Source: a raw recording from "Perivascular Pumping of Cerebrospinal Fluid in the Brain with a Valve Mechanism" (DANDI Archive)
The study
The authors image penetrating branches of the middle cerebral artery in living mice by two-photon microscopy at two depths (0 and 100 µm), with whisker air puffs used to study the blood-flow response to neural activity. The study asks how arterial wall motion could move cerebrospinal fluid along the spaces around these vessels.

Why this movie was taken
It is one of many similar recordings across mice and depths, not chosen for what it shows, so it may be uneventful. It shows a female C57BL/6JRj mouse, 80 days old, at 100 µm, the deeper plane (depth from the session name; the file's stock description says 0 µm). FITC dye in the blood makes vessel lumens bright, so their width reports vessel diameter; the vessel wall and the fluid space around it are not labelled. The single grayscale panel shows the penetrating artery in cross-section (round profile near the centre) with other vessels around it. Protocol timing: baseline 0-30 s, air puffs 30-60 s, no stimulus 60-89 s. There are 178 frames, each averaging 57 raw frames (about 0.5 s), so heartbeat pulsation is not resolved. Contrast is fixed; motion and bleaching are not corrected. Comb-like edges are a scan artefact. Scale not recorded; the picture may be rotated or mirrored.

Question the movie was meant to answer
Does the width of the artery's lumen change across the baseline, air-puff and post-stimulus periods, and if so, when and in which direction?

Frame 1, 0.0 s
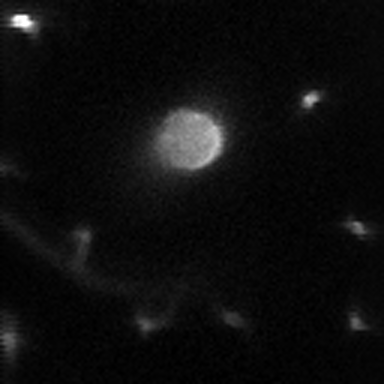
A penetrating branch of the middle cerebral artery carries blood from the brain surface down into the cortex, and here it is cut across about 100 µm below the surface. Smooth muscle rings its endothelium and sets the lumen's width by balancing contractile tone against blood pressure. In other work, active neurons, astrocytes and endothelium signal this muscle to relax, so the artery widens within a second or so and local flow rises. A widening wall should also press on the fluid space around it, which is why the study follows its motion; the air puffs due at 30 s test that response.

At the start of baseline, the artery is open and perfused: FITC-labelled plasma fills a nearly round lumen about one-sixth of the field across. Red cells exclude the dye but are blurred into an even signal by averaging. The brighter crescent along one side is probably a red-cell-poor plasma layer, or a tilt of the vessel. Small capillary-like profiles and a faint, curving vessel lie well away from the artery, consistent with the capillary-free zone known around cortical arteries. The wall and fluid space are unlabelled and lie unseen in the dark surround. One frame gives a reference width but cannot reveal the artery's tone.

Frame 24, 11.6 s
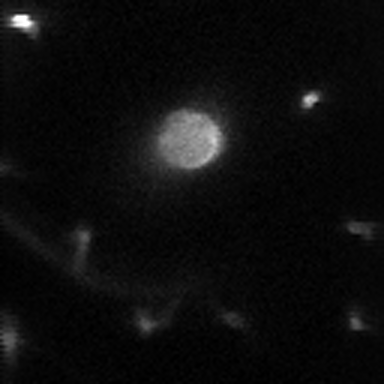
The artery is close to its resting calibre but settles slightly: its FITC-filled lumen narrows by about 3% over the first 5 s and then holds to 11.6 s, with the same nearly round outline. Nearly the whole ring draws in a little, so smooth muscle may be regaining a trace of tone as a small earlier dilation fades; a slight focus change along the vessel could look the same. Slow spontaneous oscillations in tone (vasomotion) are known in cortical arteries, but no repeating swing stands out here. The bright crescent stays on the same side, so it reflects something lasting, such as vessel tilt or a steady plasma layer, rather than a passing event.

The clearest change is in one small capillary-like vessel well away from the artery. Its plasma signal falls by about a third between 4 and 5.5 s and stays low, while the neighbouring profile nearer the artery keeps its brightness, which argues against general bleaching. Probably more dye-excluding red cells now occupy that segment, or it has slowed or plugged; a small local tissue shift remains possible.

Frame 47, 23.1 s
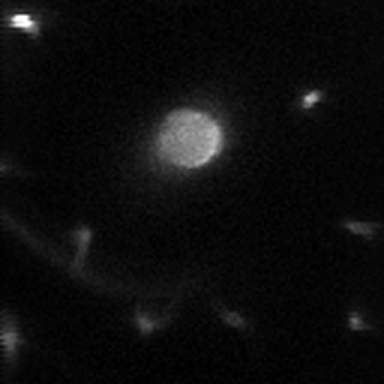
The artery is still at rest late in baseline, with its smooth muscle holding the lumen almost steady. The FITC-filled profile at 23.1 s keeps the round outline of 11.6 s and is only about 1% narrower, and no slow swing appears in between. The early narrowing has therefore nearly stopped, which fits an artery settling to its resting tone, although a slow focus drift along the vessel would look much the same. The edge opposite the bright crescent looks a little softer, more likely from slight focus drift across a tilted vessel than from wall movement.

The capillaries remain perfused with dyed plasma, and none shows a lasting change. One distant profile dims around 19 s and is back within about a second, perhaps as dye-excluding red cells pass through, though a brief tissue shift would look similar. Any vasomotion is therefore too small to resolve here, leaving a nearly stable reference for the air puffs.

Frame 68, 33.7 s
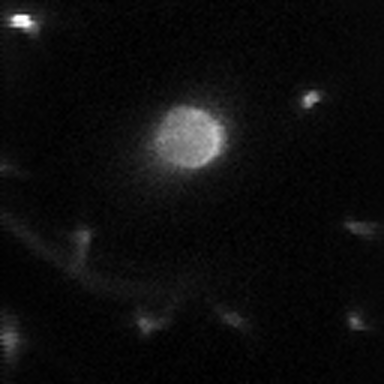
The artery appears to be starting to dilate, a few seconds into the air puffs. Its FITC-filled lumen keeps its baseline calibre through 30 s and still does at 32.2 s, but by 33.7 s it is wider along both axes, by roughly 5-10%. The neighbouring capillary profile has not moved or grown, which argues against a tissue shift or general brightening, though a focus change along a tilted artery could contribute. The timing fits neurovascular coupling: whisker-driven neurons probably trigger signals that relax the smooth muscle, letting blood pressure push the wall outward. One frame cannot yet exclude a spontaneous swing.

The widening is uneven, with one edge nearly fixed, perhaps from tilt or tethering. A dimmer rim now lies outside the bright crescent, so the crescent may not simply be a plasma layer against the wall. The expanding wall would be expected to squeeze the unlabelled fluid space, but that cannot be seen here. The capillaries show no clear matching change.

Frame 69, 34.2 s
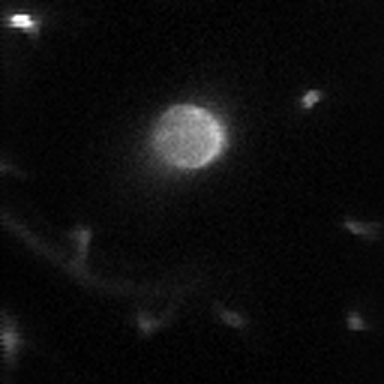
The artery is still dilating at nearly full speed. The wall holds its wider position in a second consecutive frame and moves out again, adding a further 5-6% of the diameter in half a second, about the same along every axis, so the lumen grows without becoming rounder. The flank away from the bright crescent and the arc beside it move most, the crescent side also moves out, and one stretch of the ring hardly shifts. The nearby capillary keeps its position, so local tissue drift is an unlikely cause, although it dims by roughly a tenth, so a small focus change may accompany the dilation.

Smooth muscle around the ring is probably still losing tone, letting blood pressure push the wall outward; the stretch that hardly moves may be tethered to its surroundings or tilted relative to the imaging plane. A spontaneous swing remains possible, but two large steps in succession a few seconds into the puffs fit neurovascular coupling better. The capillaries show no matching widening, as expected if the response is in the muscular artery.

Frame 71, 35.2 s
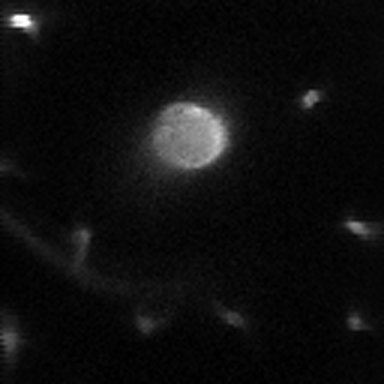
The artery is still dilating about five seconds into the air puffs, but more gently. Its lumen gains only about 3-4% along each axis over this second, compared with steps of 6% per half-second at 33.7 and 34.2 s, and is now about 15% wider than its baseline average. Its wall has stayed beyond its baseline position for four consecutive frames, moving outward each time. This makes a momentary jitter unlikely and fits smooth muscle still losing tone, probably under signals from whisker-driven neurons. A spontaneous swing is not excluded.

The newest movement is again on the crescent side, the arc beside it and the adjoining flank, while the rest of the ring barely moves, as uneven stiffness, tethering or vessel tilt could produce. The nearest capillary keeps its place, which argues against sideways tissue drift, but it is now about a fifth dimmer than in baseline, so a small focus change probably accompanies the dilation. A more distant capillary brightens only at 35.2 s, probably from fewer red cells in that segment or a slight focus change, so it is not yet evidence of a capillary response.

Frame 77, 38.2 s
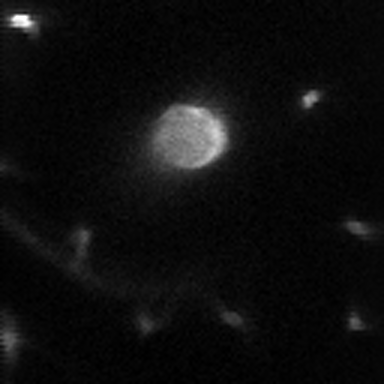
The artery has stopped dilating and is giving back a little of its width while the air puffs continue. The lumen peaks around 35.7 s at about 15% above baseline and stays near that width until 36.7 s. By 38.2 s it has narrowed by about 3%, along every axis: the flank and the arc beside the crescent retreat most, the crescent side follows slightly, and the stretch that hardly moved outward hardly moves back. The artery is still about 11% wider than at baseline.

Smooth muscle is probably regaining some tone, since nearly all the arcs that widened are now retreating; a small focus shift could contribute. In awake mice, arterioles also peaked within the first 5 s of whisker air puffs, but then widened further when puffing lasted 30 s (PMC9780254), so what follows is open. The neighbouring capillary stays in place, which argues against sideways drift. The distant capillary that brightened at 35.2 s loses most of that gain by 35.7 s but stays some 20-30% brighter than just before it. A brief gap between red cells explains the flash; the lasting part may mean more plasma in that segment or a slight focus change.

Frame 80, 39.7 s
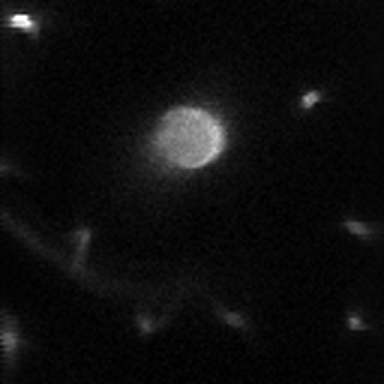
The artery is now constricting around most of its ring while the air puffs continue. The FITC-filled lumen narrows by about 4-5% along each axis over 1.5 s. The inward movement is gradual, about 1-2% per half-second, and largest between 38.2 and 38.7 s. The crescent-side edge now draws in by a similar amount to the flank and the opposite edge; only the stretch that had hardly widened stays put. Retreat from several sides favours recovering smooth muscle tone over a local stiffness effect, and the neighbouring capillary keeps its place and size, which argues against tissue drift. A focus change along a tilted artery remains possible.

More than half of the early gain is already lost, leaving the lumen about 7% wider than at baseline, so a stable plateau looks less likely. The dilating drive may be fading as neurons adapt to the puffs, or the widened muscle may be contracting myogenically; a slow vasomotion swing would also fit. A retreating wall should give the unlabelled fluid space more room, but this is not visible here.

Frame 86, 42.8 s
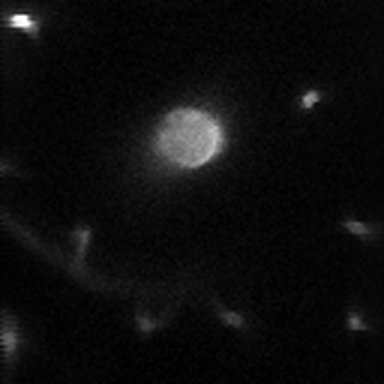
The artery is still constricting, a little more slowly, as the air puffs continue. Its FITC-filled lumen loses about 4-6% along every axis over 3 s, compared with a similar loss in 1.5 s before. The narrowing is steady rather than confined to one moment, and nearly all of the ring draws in, the crescent side and the flank away from it most. The lumen is now within about 2% of its baseline width. The nearest capillary keeps its place and size, so sideways drift is unlikely, but slight defocus could contribute.

Smooth muscle has probably regained most of the tone it lost and is nearing a balance with blood pressure. The response therefore looks like an early transient that fades during stimulation, rather than dilation held throughout the puffs. Neural adaptation, a myogenic reaction to stretch, or a vasomotion swing could each produce this; a second widening without a new stimulus would favour vasomotion.

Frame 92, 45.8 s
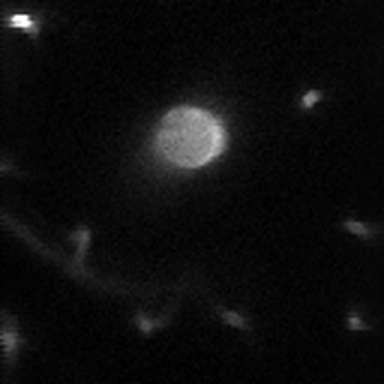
The artery finishes constricting and then widens again while the air puffs continue. The FITC-filled lumen narrows by a further 2% to reach its baseline width at about 43.8 s, edges outward at 44.8-45.3 s, and by 45.8 s is roughly 5% wider along most axes than at 44.8 s. As in the first dilation, the crescent side, the arc beside it and the adjoining flank move most, while the opposite stretch stays put. The nearest capillary keeps its place and size, so sideways drift is unlikely, though defocus along a tilted artery could contribute. A dim rim reappears outside the crescent, as it did at 33.7 s, perhaps because a tilted wall is cut differently when it moves out.

The full return to baseline followed by a new widening weakens my view of a single transient that fades. The smooth muscle is probably relaxing again, about 12 s after the first dilation began, close to the roughly 0.1 Hz vasomotion known in cortical arteries. Because the puffs are still running, renewed neural drive, perhaps with whisking or arousal, remains equally possible.

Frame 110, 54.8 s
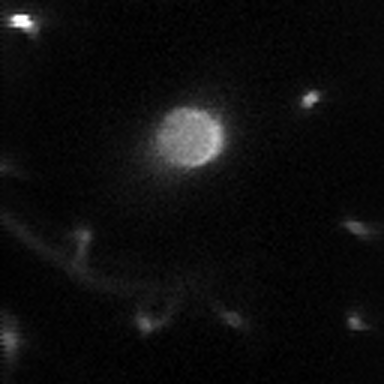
The artery completes most of a second, shallower cycle: it widens a little more, then slowly constricts while the air puffs are still running. The FITC-filled lumen reaches about 9% above baseline at 46.3-47.3 s, roughly half the height of the first dilation. From about 48 s it narrows in small steps, losing about 5% by 54.8 s, when it is still some 3% wider than at baseline. The crescent side, the arc beside it and the adjoining flank all retreat, the same arcs that had moved out. The nearest capillary keeps its place, which argues against sideways drift, though slight defocus could contribute.

Smooth muscle has probably regained tone gradually, more slowly than it lost it. Two wide phases about 12 s apart during continuing puffs could be a vasomotion-like swing. Because baseline showed no such swing, stimulation may have triggered or amplified it, but fluctuating whisking or arousal remains possible. The dim rim outside the crescent seems to persist while the width is steady, so wall motion alone does not explain it; vessel tilt may.

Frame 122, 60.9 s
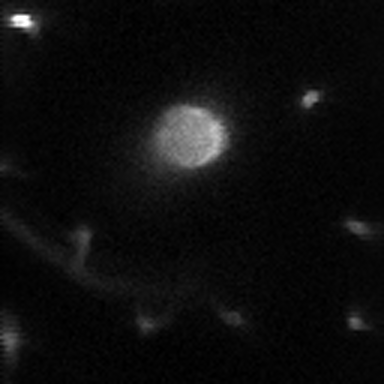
The artery dilates for a third time, just as the air puffs are due to end. Before that it had finished its slow constriction: the lumen narrowed by another 3% after 54.8 s, reached its baseline width at about 57 s and held it until 59.9 s. Within the next second the FITC-filled lumen widens by about 7%, slightly more along the crescent axis than across it, and the dim rim outside the crescent returns.

Wide phases starting near 33, 45 and 60 s show a repeating, somewhat irregular swing in muscle tone, with fast relaxation and slower recovery. The first dilation lagged puff onset by over 3 s, so a response to the puffs stopping would be unusually quick. Movement may link the two: in awake mice, whisker air puffs prompted running at both their onset and their offset (PMC9780254), and such bouts could relax the muscle. No behaviour is recorded here.

The nearest capillary keeps its position, but it and some distant small vessels dim slightly, so a small focus shift, perhaps from the animal moving, may exaggerate the widening. Following frames must show whether it lasts.

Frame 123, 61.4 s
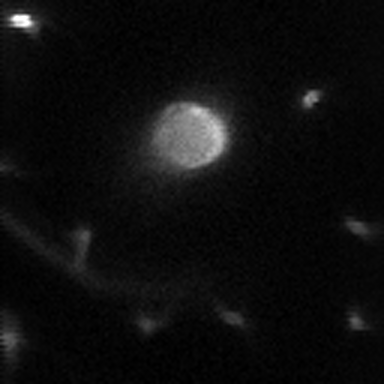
The artery is still dilating just after the air puffs are due to end, so the third widening has lasted into a second frame. Its FITC-filled lumen gains another 5-6% in half a second and now stands about 13% above baseline. All axes widen, by roughly 4-7%, but most of the movement comes from the arc beside the crescent and the adjoining flank away from it; the crescent side moves less, and part of the ring hardly at all. The nearest capillary keeps its place and size, which argues against sideways drift, though focus change along a tilted artery could still contribute.

The size and pace resemble the first dilation at 33.7-34.2 s, and the same arcs move most. Smooth muscle around the ring probably loses tone together, but uneven stiffness or tethering may let some arcs yield further than others. This repetition fits a recurring relaxation of the same wall, but does not separate vasomotion from a burst of whisking or arousal.

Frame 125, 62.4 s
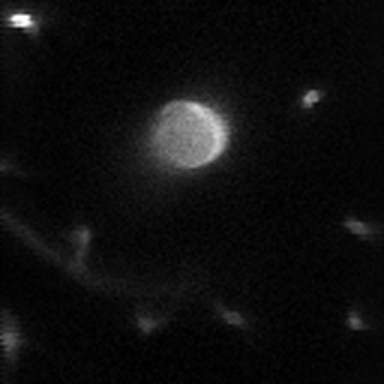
The artery is still dilating just after the puffs are due to end, but the third widening is slowing towards a plateau. Its FITC-filled lumen gains about 4% over this second, whereas the previous half-second alone brought 5-6%, and most of the gain comes by 61.9 s. It is now about 17% wider than at baseline, slightly beyond the first dilation and the widest so far. The arc beside the crescent and the adjoining flank move most, while the opposite stretch stays put. Smooth muscle has probably lost most of the tone it will lose this time, and wall tension is again nearing balance with blood pressure. The nearest capillary has barely moved, far less than the wall, so sideways drift cannot explain the widening; its slight dimming leaves room for a small focus change.

The crescent stands inside the edge, with a dim rim outside it, as in the earlier wide phases; a tilted or slightly defocused wall could explain that. The persistence shows this was no one-frame jitter, but vasomotion and arousal remain unseparated.

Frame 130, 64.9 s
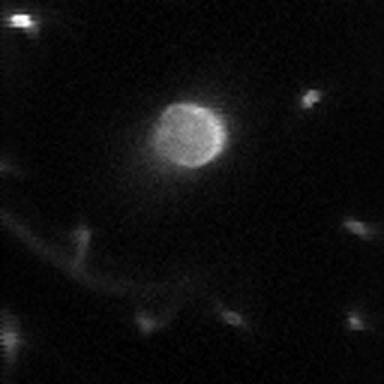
The artery has passed its third peak and is slowly constricting, a few seconds after the puffs are due to end. Its FITC-filled lumen narrows in small steps by roughly 5% across the crescent axis and perhaps 3% along it over 2.5 s. Most of the retreat is in the arc beside the crescent and its adjoining flank, where the outline had filled out around 61.4 s; the opposite edge barely moves. The nearest capillary keeps its place, which argues against sideways drift, though slight defocus could contribute. The plateau I expected at 62.4 s was therefore brief.

Smooth muscle is probably regaining tone, more slowly than it lost it, as in the earlier cycles. This fits a recurring swing, but stimulus withdrawal or fading arousal could also explain it.

The dim rim shrinks and the crescent moves back toward the edge as the lumen narrows, so the rim seems to accompany the wide state, perhaps through tilt.

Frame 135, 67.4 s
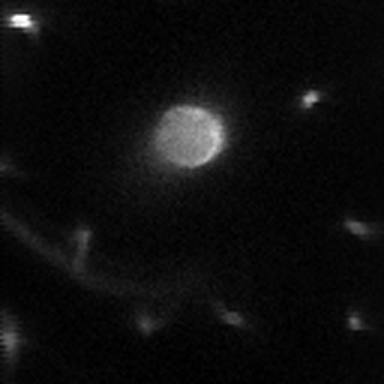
The artery is still constricting about seven seconds after the puffs are due to end, so its smooth muscle is probably continuing to regain tone. Its FITC-filled lumen narrows by roughly 3-5% along each axis over 2.5 s, in small steps with no abrupt jump. The arc beside the crescent and the crescent-side wall retreat, while the opposite edges barely move. The nearest capillary keeps its place, which argues against sideways drift. The crescent's arm along the retreating arc dims slightly, so a small tilt or focus change may contribute.

The third cycle therefore repeats the earlier asymmetry: the wall widened within a second or two but has now been recovering for about five. In other arteries, removal of a dilating signal can let tone return this gradually, so stimulus withdrawal and a vasomotion-like swing both still fit. The earlier wide phases began 12-15 s apart; a fourth near 72-75 s, without puffs, would favour an intrinsic swing, although spontaneous whisking or arousal could also cause one.

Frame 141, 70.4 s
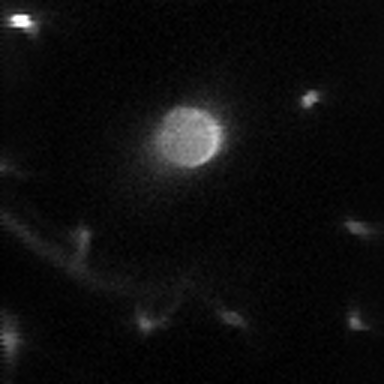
The artery is still constricting about ten seconds after the puffs are due to end, but each step is now close to the blur of its edge, so its smooth muscle is probably nearing a new balance with blood pressure. The FITC-filled lumen loses roughly 3-5% along the crescent axis and about 3% across it over 3 s, with no abrupt step. The crescent-side wall and adjoining arc again retreat most, while the far side of the cross axis barely moves. The nearest capillary keeps its place, which argues against sideways drift; a distant capillary-like segment becomes clearer, so a slight focus change may contribute.

The dim rim has almost gone and the crescent lies at the edge again, which supports the rim accompanying the wide state. Recovery has now lasted about eight seconds after a dilation of only one to two. No fourth widening has begun, so fading stimulus drive and an intrinsic swing remain unseparated.

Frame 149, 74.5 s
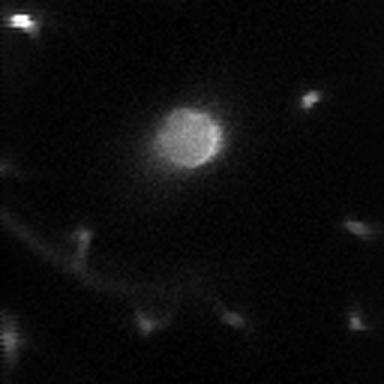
The artery finishes its slow constriction and reaches its baseline calibre about 14 s after the puffs are due to end, so its smooth muscle tone and blood pressure are probably back near balance. The FITC-filled lumen loses a further 3% along each axis between 70.4 and 74.5 s, in steps too small to see from one frame to the next, mainly by retreat of the arc beside the crescent and the flank away from it. Recovery from the third dilation has therefore lasted about 12 s, several times longer than the widening. The outline looks slightly more angular, with softer edges, probably from slight defocus or small movements during averaging, and the nearest capillary keeps its place.

No fourth widening appears in the 72-75 s window I suggested. That weakens a regular 12-15 s swing and leans towards the puffs having driven or amplified the earlier cycles, although an irregular swing could still come later. A faint rim outside the crescent returns from about 72.4 s without widening, so the rim is a less reliable sign of the wide state than I suggested; tilt or focus probably contributes.

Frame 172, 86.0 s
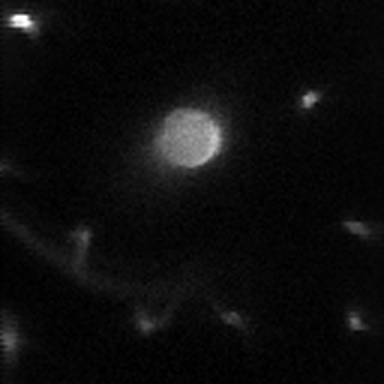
The artery is holding its recovered calibre to 86 s, about 26 s after the puffs are due to end, so smooth muscle tone and blood pressure remain near balance. The FITC-filled lumen stays within about 1-3% of its width at 74.5 s, close to the blur of its edge, and shows no sustained widening in between. The outline is slightly smoother and the edge opposite the crescent softer, as late in baseline, which probably reflects focus on a tilted vessel. The capillaries keep their places and remain perfused.

The wide phases each took several seconds to recede, so a fourth of similar size should have been visible. Quiet before and after, with three dilations beginning near 33, 45 and 60 s, favours puffs having driven or amplified the swings, perhaps through whisking or arousal, over a steady intrinsic rhythm. One recording cannot exclude irregular vasomotion. With the wall nearly still, slow arterial motion should now displace little fluid around the vessel, although heartbeat pulsation is unresolved and the fluid unlabelled.

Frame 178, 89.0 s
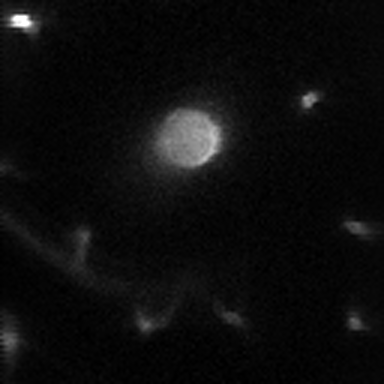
The artery did not visibly change over the last 3 s: its FITC-filled lumen keeps the same width to within the blur of its edge, so smooth muscle tone and blood pressure remain near balance 29 s after the puffs were due to end. The slight unevenness along the crescent side varies from frame to frame and is probably small motion during averaging. The nearest capillary and the distant small vessels keep their places and stay perfused.

Across the recording, the lumen settled by a few percent early in baseline, widened three times from about 33, 45 and 60 s, returned to baseline width after each, and settled after about 74 s at the width it had just before the puffs. Each widening took about two seconds and each recovery eight to twelve, as expected if muscle relaxes quickly and regains tone slowly. The quiet ending adds a little support for puffs, whisking or arousal driving the swings, but one recording cannot exclude irregular vasomotion. Any fluid movement around the wall remains inferred, because that space is unlabelled.

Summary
Smooth muscle around this penetrating artery sets its lumen by balancing contractile tone against blood pressure; in other work, active neurons signal it to relax, raising local flow. The FITC-filled lumen narrowed by a few percent early in baseline and then stayed nearly steady to 32 s. It widened from about 33.2 s, a few seconds into the air puffs, and was about 15% above its baseline average by 35.2 s. It returned to baseline width by about 44 s, widened again to about 9% at 46-47 s, and was back to baseline by about 57 s, all during puffs. A third widening began at about 60.4 s, peaked at about 17% at 62.4 s and receded by about 74 s; the artery then stayed quiet until 89 s. Dilation took about two seconds and recovery eight to twelve, as expected if muscle relaxes quickly and regains tone slowly. Puff-driven neural activity probably started these swings, perhaps with movement or arousal. A widening wall should squeeze the surrounding fluid space and the soft tissue beyond it (modelled and measured in PMC7441569), but neither effect is measured here.

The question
Mostly answered for this trial. The lumen's width does change: nearly steady in baseline apart from a few percent of early narrowing, wider from about 33 s and again from about 45 s during the puffs with full recovery after each, wider again from about 60 s at puff offset, then back to its pre-puff width from about 74 s. Four other recordings of the study (two from this mouse, two from other mice) also widened at 33-34 s, which ties the first dilation to the puffs. All four widened again somewhere between 59 and 65 s, so the third dilation probably relates to puff offset too, though one began slightly before 60 s. The mid-puff widening varied in timing or was absent. Puff times come from the protocol, no behaviour is recorded, and small focus shifts may alter the measured size.

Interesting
First, dilation recurred instead of holding or building through the puffs. In awake mice, 30 s of whisker puffs gave an early peak and then growing dilation, with running at puff onset and offset (PMC9780254). Movement bouts at onset and offset could therefore explain the two large dilations here, and vasomotion or another bout the smaller middle one. I am confident of the swings, moderately of the link to puff onset and offset, and not of the mechanism; whisker, pupil and running records with smooth-muscle calcium imaging would separate these.

Second, the wall moves unevenly: the arc beside the crescent and the adjoining flank move most, the crescent side less, and one stretch of the ring hardly at all, in all three dilations. Tethering, uneven stiffness or tilt could explain this; if real, fluid would be squeezed unevenly. I am fairly sure of the asymmetry, not of its cause; a labelled wall and fast image stacks would test it.

Third, a faint capillary link far from the artery is clearer at 0.0, 54.8 and 89.0 s than at 35.2 and 64.9 s. It and the nearest capillary dim by roughly a fifth at the large dilations, and the nearest capillary shifts by about 2% of the artery's diameter or less. Tissue may move slightly through the focal plane during dilation, from the animal moving or vessels swelling. The sideways shift is too small to explain the widening. Confidence in the cause is low; axial motion tracking with locomotion recording would test it.

